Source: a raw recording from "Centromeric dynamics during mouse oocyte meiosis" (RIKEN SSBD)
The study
A collection of confocal time-lapses of mouse oocytes in meiosis, on SUMO, PIAS ligases, Sgo2 and PP2A at centromeres, and on centromeric cohesion.

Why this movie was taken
It is one of several recordings of oocytes expressing mEGFP-PIAS1, a SUMO ligase fusion; sister recordings use its dominant-negative C350S form. It was not selected for what it shows and may be uneventful. Left: fluorescence, a maximum projection of 10 planes 2.7 µm apart; green is mEGFP-PIAS1, magenta is H2B-mCherry (chromosomes). Right: transmitted light, middle plane only. 105 frames about 9.46 min apart, 0 to 983.4 min; the meiotic stage at the start is not recorded. Field 30 µm, 0.094 µm per pixel; no clock or scale bar is described. Depth is lost in the projection, and fast events fall between frames. Images are smoothed, gamma 0.8, with one fixed contrast per channel, so a weak channel may show mostly background. Bleaching is uncorrected. Two frames are missing and black. Jumps of the whole field are probably the microscope re-centring. No drug or stimulus is mentioned.

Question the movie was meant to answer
Not stated; probably, where is PIAS1 relative to the chromosomes during oocyte meiosis, and does this change with time?

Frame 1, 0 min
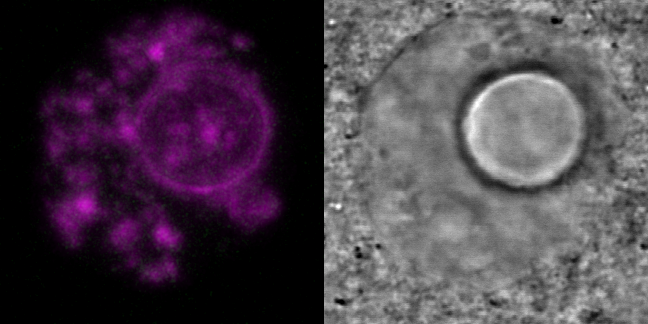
The oocyte is arrested in prophase of meiosis I, its chromosomes still decondensed inside an intact nucleus, the germinal vesicle. In transmitted light this nucleus is a smooth area roughly 25 µm across within granular cytoplasm, and it holds one large, round nucleolus of about 11 µm. H2B-mCherry shows chromatin wrapped around the nucleolus as a nearly closed rim, with further clumps spread out toward the nuclear edge. Such a rim is typical of the surrounded-nucleolus state, which in other work marks largely silenced, meiotically competent oocytes. The brightest foci are probably chromocentres, where pericentromeric heterochromatin clusters; those over the nucleolus probably lie on its upper or lower surface, flattened onto it by the projection.

Mouse oocytes hold this arrest through high cAMP, which keeps CDK1 low. When CDK1 rises, the envelope breaks down, bivalents condense and a spindle assembles; separase then cuts arm cohesin, while Sgo2–PP2A protects cohesin at centromeres. PIAS1 helps attach SUMO to target proteins, so the recording can test whether it joins chromatin or centromeres as meiosis proceeds. mEGFP-PIAS1 is faint but already clearly nuclear: it fills the germinal vesicle, is about twice as bright where chromatin is dense as where it is sparse, and is near zero in the cytoplasm. The low level perhaps means that little fusion protein has yet been made from recently injected mRNA.

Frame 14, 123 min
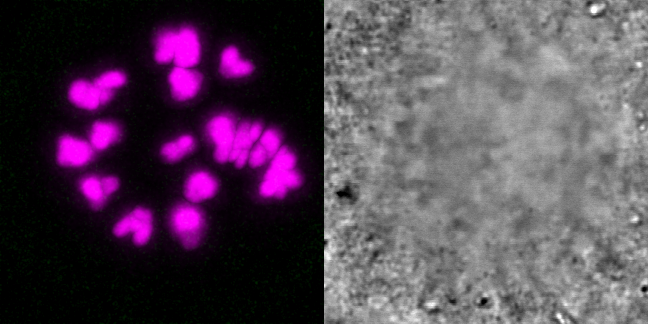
The oocyte has resumed meiosis and is now in prometaphase I, probably because CDK1 has become active. Chromatin draws into threads by 19 min, while the nucleolus persists and the nuclear edge has become uneven. By 28 min both the nuclear boundary and the nucleolus have gone, so envelope breakdown is complete between these times; the oocyte was therefore probably already leaving arrest at 0 min.

mEGFP-PIAS1 reports the same event: its nuclear signal falls about fourfold between 9 and 19 min, before the boundary vanishes, and is gone by 28 min. The envelope has probably become leaky by 19 min, letting the protein dilute into the large cytoplasm.

The chromosomes condense most abruptly across breakdown, then shorten more slowly from elongated bodies into compact bivalents by 57–85 min. H2B-mCherry brightens sharply, as expected when the same histones are packed more tightly.

The bivalents then spread from irregular groups into an open ring about 20 µm across by 104–123 min, with a few inside it. This resembles the prometaphase belt described in other mouse oocytes, where bivalents surround the forming spindle, though no spindle is visible here. mEGFP-PIAS1 now stays near background; weak chromosomal binding cannot be excluded.

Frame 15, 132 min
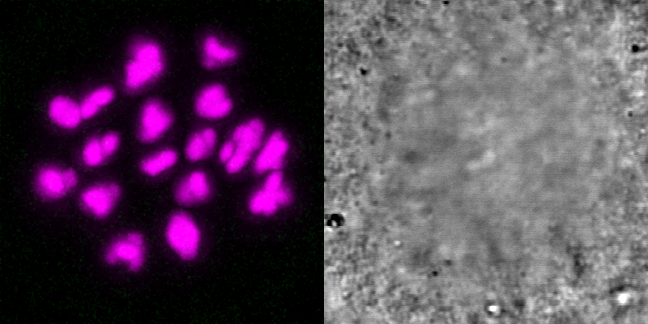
The oocyte remains in prometaphase I, and its bivalents are still being moved about and separated. The crowded groups at the edge of the set are opening up: the cluster of about three has come apart, and neighbouring pairs now show clear gaps, leaving about 17 separable bodies. A mouse oocyte has 20 bivalents, so the rest are probably overlapped in projection. Several bodies show two lobes, as expected of paired homologues.

More bivalents now lie inside the former ring, filling it into a loose disc of similar width. This weakens the earlier belt reading: they may instead cover the surface of a ball of microtubules, as described in other mouse oocytes before the belt forms, or a tilting belt may look filled in projection. Motors and early side-on microtubule attachments probably drive these moves of several micrometres. The granule-poor region persists around the chromosomes, but no spindle is resolved. mEGFP-PIAS1 remains near background.

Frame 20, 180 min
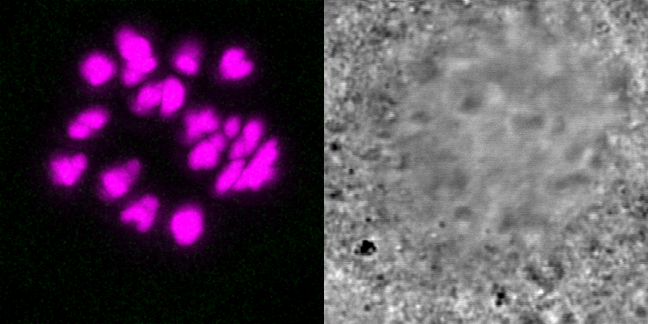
The oocyte is still in prometaphase I, with its bivalents regrouping around a cleared centre. Most of the clearing happens by 142–151 min, as the inner bivalents shift to one side; the gap then persists while movement slows to a drift. Meanwhile several bivalents crowd together along that side by 170–180 min, so the ring is uneven and in places two deep. The whole set narrows slightly, from about 24 to 21 µm.

This strengthens the belt reading again: bivalents scattered over a ball should usually project across its centre too. Faint bodies in transmitted light match several bivalents, including inner ones, suggesting these lie near the middle plane. The belt is probably seen nearly along its axis, with microtubules filling the gap, though none are visible.

Some bivalents lengthen and others turn V-shaped. Changing tension at kinetochores or simple rotation could explain this, so stable bi-orientation is unproven. No homologues visibly separate, and mEGFP-PIAS1 remains near background.

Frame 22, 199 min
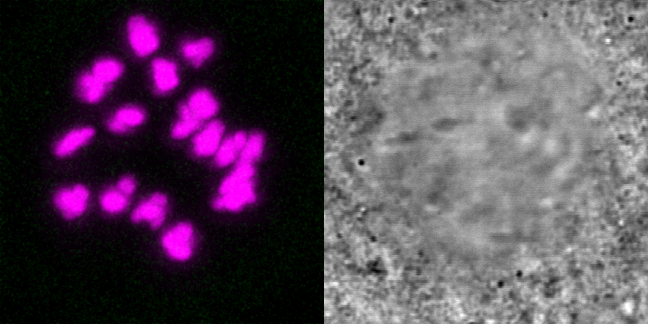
The oocyte remains in prometaphase I, and the slow drift has given way to renewed bivalent movement, so the arrangement at 180 min was not a settled belt. Two neighbours near the inner edge separate to about 5 µm, mostly between 189 and 199 min. On the crowded side, an outlying V-shaped bivalent seems to join the inner row, having already moved some 3 µm inward by 189 min. Neighbours moving in different directions points to local forces on individual bivalents, probably from motors and changing kinetochore–microtubule attachments, rather than rotation of the whole set alone.

The upper and lower bivalents also move apart, stretching the set from about 20 to 23 µm along one axis and widening the cleared centre, so the earlier narrowing did not continue. A growing microtubule mass or a tilting belt could explain this; spindle elongation is unproven. No homologues visibly separate, and mEGFP-PIAS1 remains near background.

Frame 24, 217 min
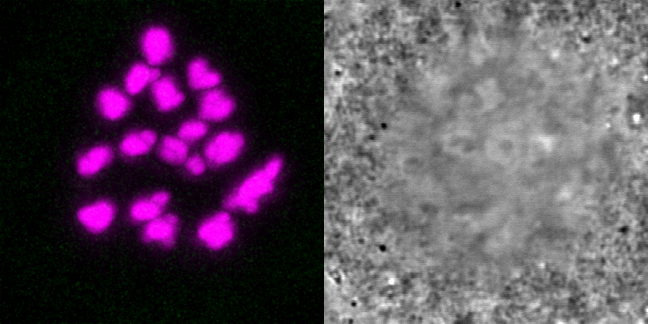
The oocyte remains in prometaphase I, about three hours after envelope breakdown, with its bivalents still changing partners and places. By 208 min the touching pair at the upper left pulls apart, reaching about 3.5 µm between centres by 217 min; each body matches its neighbours in size, so these are probably two bivalents rather than separating homologues. On the crowded side, an outer bivalent detaches from its neighbours and then overlaps one again, while two above it close from about 6 to 3 µm apart.

A small, dimmer body appears inside the ring by 208 min, and with others it extends a row across the former centre, leaving the clear gap mainly below it. The set also shortens again, from about 22 to 20.5 µm. This weakens the belt reading once more: a tilted belt or bivalents over a microtubule ball fits better. Such reversals suggest attachments are still being made and lost, as known from other mouse oocytes at this stage. mEGFP-PIAS1 remains near background.

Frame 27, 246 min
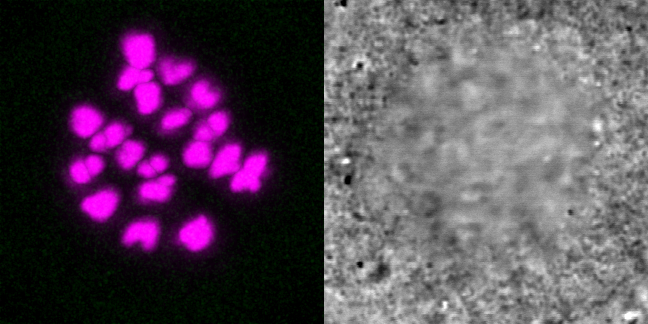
The oocyte remains in prometaphase I about 3.5 hours after envelope breakdown, with its bivalents separating from clumps and probably starting to align. The long body on the crowded side resolves by 227 min into two parallel ones, about 2.4 µm apart at 246 min and each of neighbour size, so these are two bivalents. About 19 bodies are now countable, close to the expected 20. A touching lower pair moves apart late, from about 2.6 to 4.5 µm after 236 min. The small dim body of 208–217 min is probably part of a small bivalent that leaves an inner chain by 236 min and now shows two equal lobes; its homologues remain joined.

Many central bivalents now lie nearly parallel, as if pulled toward opposite poles along a shared axis partly in the image plane. That is early bi-orientation at most, and it weakens the end-on belt reading. The set stays about 20.5 µm long, with no plate. mEGFP-PIAS1 is still faint, but its diffuse cytoplasmic level has risen several-fold since 123 min, probably through continued synthesis; the bivalents exceed it slightly, so weak binding is possible.

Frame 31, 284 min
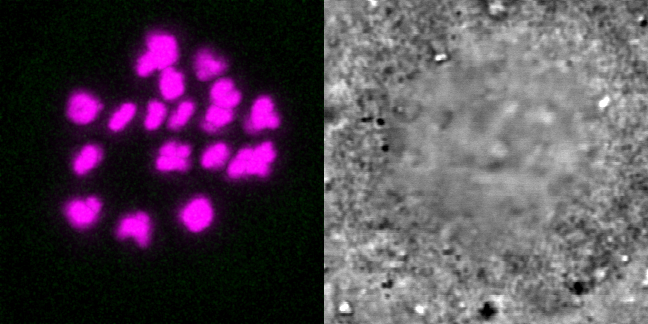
The oocyte is still in prometaphase I about four hours after envelope breakdown, but its bivalents now share a more common orientation. All 20 can be counted at 274 min, matching the expected number. The outer body on the crowded side opens between 255 and 274 min into two neighbour-sized bodies about 5 µm apart, so the 246 min count of 19 included two overlapping bivalents there. By 284 min two of that group overlap again, so spacing remains unstable.

Six bivalents fall into a row across the set, mostly between 274 and 284 min; two near its middle close from about 5.4 to 2.4 µm apart since 246 min. Several slender bivalents lie parallel but oblique to the row, probably stretched by opposing kinetochore pulls. This supports early bi-orientation without proving it. The other bivalents lie around a gap that has widened on one side, and the set stays about 20 µm long, so this is not a metaphase plate. No homologues visibly separate. Diffuse mEGFP-PIAS1 keeps rising slowly, and the bivalents remain only slightly brighter than the cytoplasm, without distinct foci.

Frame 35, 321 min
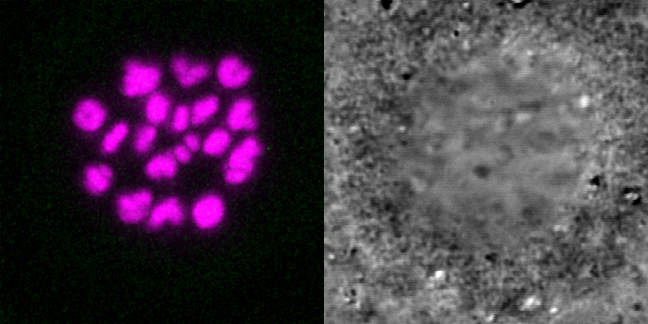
The oocyte is still in prometaphase I, about 4.8 hours after envelope breakdown, but its bivalents are now drawing together. The set shrinks from about 20 µm across to 16–17 µm: its width falls early, by 293 min, and its length mainly after 312 min. In that last step the lowest bivalents close up, one pair going from about 5 to 3 µm apart. This fits bivalents gathering toward a spindle equator, although rotation of the set could shorten it in projection.

The row seen at 284 min staggers by 293 min, so it was not the start of a plate. One bivalent even moves outward to the upper edge by 312 min, showing that positions remain unsettled.

The smallest bivalent leaves its partner by 293 min; its lobes merge at 303 min, then reappear, reaching about 1.4 µm apart by 321 min. Fluctuating kinetochore tension or rotation could explain this. With no coordinated separation elsewhere, anaphase is unlikely. mEGFP-PIAS1 stays faint and mostly diffuse, but the bivalents are about a third brighter than the surrounding cytoplasm, which suggests weak binding before any division.

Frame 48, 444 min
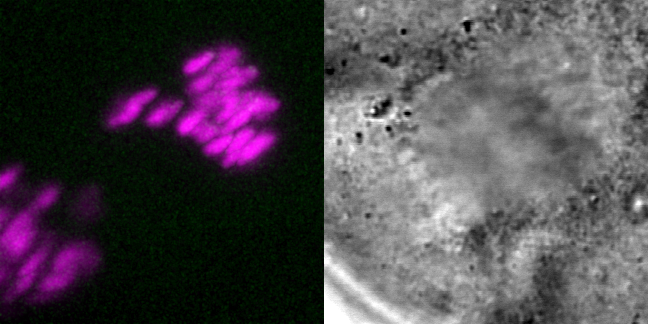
The oocyte has entered anaphase I, nearly 7 hours after envelope breakdown: its homologues come apart between 426 and 435 min, when the bivalents give way to many smaller, thinner bodies, and by 444 min they form two groups. Up to about 359 min the bivalents only crowd together; by 407–426 min many lie parallel, some stretched to about 6 µm, roughly twice their earlier length. Bi-oriented kinetochores were therefore probably pulling against cohesin that still held the homologues together, and the groups part along that same axis, supporting the earlier reading of early bi-orientation.

The groups are now about 20 µm apart, one near the oocyte surface, which has come into view and is probably the future polar body side. This speed fits APC/C-activated separase cutting arm cohesin, then spindle elongation. No tight plate is seen beforehand, and two bodies trail the inner group, perhaps from late alignment or faulty attachments. The outer group is cut off by the field, so equal segregation cannot be checked.

mEGFP-PIAS1 has been gathering on the chromosomes since before this division: their excess over cytoplasm roughly triples between 331 and 426 min while H2B-mCherry stays level. At 444 min a few faint foci appear on the inner group.

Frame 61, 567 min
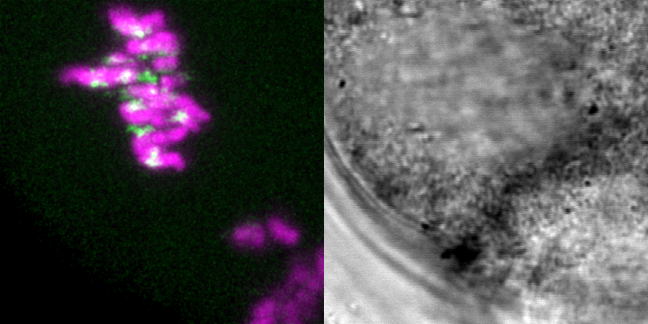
The oocyte has finished its first division and is aligning chromosomes in prometaphase II, as PIAS1 builds up strongly on the retained set. The retained chromosomes pack into a mass about 10 µm across by 463 min, taking in the trailing bodies, so those were not lasting laggards. They stay condensed, with no nucleus re-forming, loosen by 511 min and scatter over about 20 µm by 530 min, about 90 min after anaphase onset, as timed in other mouse oocytes (PMC6680117). They then draw into a loose plate about 15 µm long by 567 min, within a granule-poor spindle-like zone, with one dyad still protruding.

mEGFP-PIAS1 forms about 14 faint foci by 482 min and peaks at 511–567 min, partly beyond H2B when the chromosomes scatter. The cytoplasmic level hardly changes meanwhile, so recruitment explains this better than synthesis; without a centromere marker, centromeric location is unproven. The polar body, outlined by 548 min, holds chromatin without detectable PIAS1, so recruitment differs between the two sets.

A PIAS1 patch free of H2B appears between the separated sets as a thin line at 492 min, is about 3 µm across at 501–511 min, then fades. It probably marks the midzone, as the worm PIAS protein does in early anaphase (PMC6679583).

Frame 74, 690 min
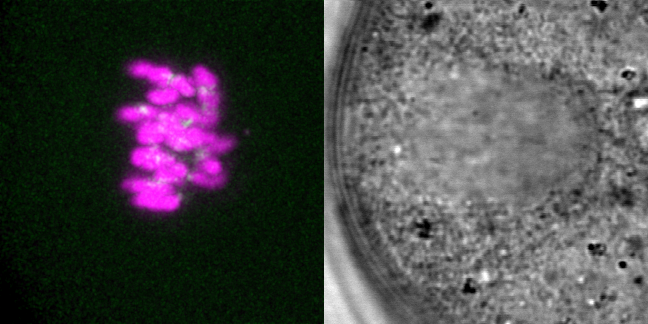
The oocyte is still in late prometaphase II about four hours after anaphase I, and PIAS1 thins on its chromosomes without leaving them while dyads keep jostling for position. Congression at this division took about 70 min in other mouse oocytes (PMC6680117), so alignment here is slow. mEGFP-PIAS1 holds its peak to 577 min, dims by 586 min and falls to under half by 634–662 min. About 20 weaker foci persist, and the signal is edging up again by 690 min. H2B-mCherry stays bright and cytoplasmic PIAS1 rises slightly, so bleaching, focal drift or wholesale degradation are unlikely. Weaker binding or lost substrates fit better, perhaps as CDK1 activity recovers. The midzone patch is barely detectable by 577–586 min, near the boundary with the polar body.

The protruding dyad seen at 567 min is no longer distinct by 586 min. Another stands clear on the opposite side at 605 min and appears drawn back by 624 min, as expected when kinetochore attachments are corrected. The plate remains loose, about 14 by 11 µm, across the middle of a granule-poor, spindle-shaped zone about 19 µm long. Most dyads lie along that zone's axis, consistent with bipolar pulling. No sister chromatids visibly separate.

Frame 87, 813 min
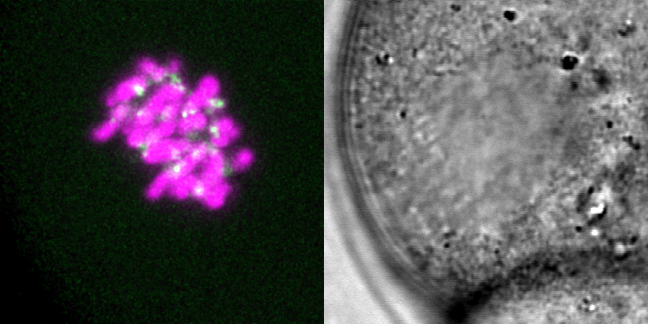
The retained chromosomes remain in late prometaphase II, over six hours after anaphase I, and mEGFP-PIAS1 builds up on them again. Its chromosomal signal climbs steadily from 690 min by about two-thirds, levels off by 747–757 min, and forms patches and then sharp foci on and between many dyads by 813 min. The cytoplasmic level stays flat, so renewed binding, through changed substrates or turnover, explains this better than growing supply. H2B-mCherry shows no decondensation or sister separation, so meiotic exit is an unlikely cause. This also weakens the 690 min proposal that recovering CDK1 activity displaces PIAS1. Centromeric location remains unproven.

At 794 min PIAS1 also forms a beaded thread reaching about 3 µm beyond the plate along the dyad axis, reduced to a dot by 804 min. Weak H2B-mCherry follows the same line, so it is probably drawn-out chromatin rather than a bare spindle fibre.

One dyad swings out toward the cortex at 728 min and has rejoined by 756 min, consistent with attachment correction. The dyads and granule-poor zone tilt together, mostly by 756 min, suggesting that the whole spindle or oocyte rotates. The plate has not tightened, staying about 15 µm long.

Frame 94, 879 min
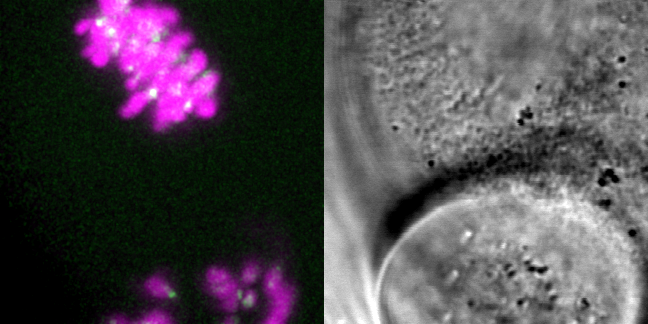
The oocyte is still condensed and unsegregated more than seven hours after anaphase I, and its retained chromosomes keep PIAS1. The dyads lie mostly parallel along the spindle axis, but ones at the edge keep protruding and drawing in, so the plate is still loose, about 14–15 µm long. Its slight narrowing at 879 min is too recent to call tightening. No sister chromatids visibly separate; unfertilised mouse oocytes normally hold metaphase II by restraining APC/C through Emi2.

mEGFP-PIAS1 foci persist throughout at a steady level, so this renewed build-up has outlasted the first peak. One stays near the inner end of a protruding dyad from 860 to 879 min. Sister centromeres would be expected there, but others lie between dyads, so centromeric location remains unproven.

The polar body comes into view with its chromatin still in separate clumps, and PIAS1 foci lie on or beside some of them. Its chromatin showed none up to 586 min at similar H2B-mCherry brightness, so PIAS1 probably arrived there later. PIAS1 association therefore probably does not require alignment on the oocyte's second spindle.

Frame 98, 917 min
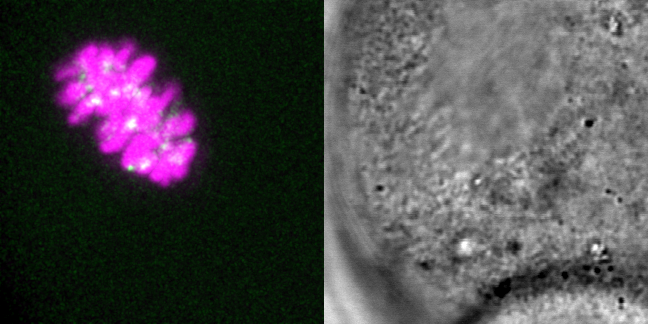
The oocyte remains condensed with its sister chromatids together nearly eight hours after anaphase I, still correcting chromosome positions rather than leaving meiosis. The protruding dyad followed since 860 min swings out furthest at 898 min, when a clear gap opens beside it and about 5 µm of its length is exposed. It is drawing back by 908 min and is no longer distinct at 917 min, consistent with attachments being released and remade. The now fully visible plate is still about 15 µm long, so the slight narrowing at 879 min did not lead to tightening along its length.

mEGFP-PIAS1 foci persist, but their shape and brightness change between frames. At 898 min one lies near mid-length of the exposed dyad, so the 879 min "inner end" position was probably partial concealment. Mid-length fits paired sister centromeres if this is one dyad, since mouse centromeres lie at chromatid ends. Yet foci also line the outer edge of a neighbouring clump at 908 min, so a purely centromeric location remains doubtful.

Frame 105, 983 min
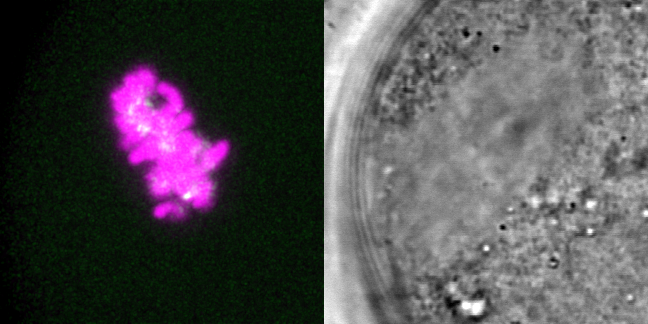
The oocyte ends the recording still condensed, about nine hours after anaphase I, with chromosome positions still being corrected and no coordinated sister separation. A dyad at one end of the plate protrudes at 936–946 min, remains out at 964 min and is drawn back by 974 min. At 983 min a small body stands almost detached at that end; it may be the same dyad turned, and a lone chromatid cannot be excluded. Another slender body juts out along the spindle axis at 964–983 min. The plate stays about 14–15 µm long. The granule-poor zone reaches toward the nearby cortex, suggesting one spindle pole points there, although mouse metaphase II spindles usually lie parallel to the surface.

mEGFP-PIAS1 persists but keeps rearranging: foci form lines of 3–4 µm along chromosome edges at 946 and 964 min, then break up. Together with foci between dyads, this argues against exclusively centromeric binding; perhaps PIAS1 exchanges with chromosome surfaces or spindle fibres.

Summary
Meiosis halves the chromosome set in two divisions, and cohesin decides which chromosomes stay joined at each one. The oocyte leaves prophase arrest as its envelope breaks down between 19 and 28 min, probably because CDK1 rises; its chromatin condenses into compact bivalents by 57–85 min. For over six hours the bivalents keep changing positions: 20 are countable at 274 min, the set contracts by 321 min, and many are parallel and stretched by 407–426 min, consistent with bi-orientation against remaining cohesin. Homologues come apart between 426 and 435 min, as expected when separase cuts arm cohesin, and form two groups by 444 min. The retained chromosomes never form a nucleus. They gather into a loose plate within a granule-poor, spindle-like zone by 567 min, and a polar body is outlined by 548 min. Individual dyads then swing out and return, with no coordinated sister separation by 983 min, fitting a metaphase II-like arrest; in other mouse oocytes inhibited separase, more than robust cohesin protection, keeps sisters joined at this stage (PMC12436617). mEGFP-PIAS1 starts in the nucleus, disperses at envelope breakdown, and gathers on chromosomes weakly before anaphase I and strongly after it.

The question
The movie answers in part. mEGFP-PIAS1 is nuclear and richer on dense chromatin at 0–9 min, and lost by 28 min. Its diffuse level then rises slowly. Chromosomes exceed it slightly by 246–321 min, more clearly by 426 min, and carry faint foci from 444 min. The chromosomal signal peaks at 511–577 min, falls to under half by 634–662 min without vanishing, rises again to 757 min and persists to 983 min. Its association therefore changes with time. Rising protein level may explain part of the slow early increase, but not the steep rise after anaphase I or the later fall and recovery, when the cytoplasmic level is nearly flat. Without a centromere marker, and with depth projected, centromeric location is unproven; foci between dyads argue against exclusively centromeric binding.

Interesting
- Chromosomal PIAS1 falls by more than half after 577 min and recovers, while H2B-mCherry stays bright and the cytoplasmic pool does not fall. Changed substrates or turnover could cause this. Two sister C350S recordings show no chromosomal enrichment, so binding may need ligase activity or its products. One wild-type sister gathers PIAS1 on bivalents from about 500 min without visibly dividing, so anaphase I is not required. Full stacks of more oocytes at matched expression would test both.
- PIAS1 also appears away from the main chromatin: a roughly 3 µm patch between the separating sets at 492–577 min, probably the midzone and also seen in a sister oocyte, and a thread at 794 min that carries weak H2B, so probably drawn-out chromatin. Imaging tubulin, CENP-C and DNA together would test this.
- Homologues separate without a tight plate seen beforehand, and the second plate stays loose until the end. The looseness is fairly certain, though tilt contributes; PIAS1 overexpression, light damage or weak attachments could cause it. Controls with H2B-mCherry alone, C350S and lower light, plus cold-stable microtubule staining, would separate these.

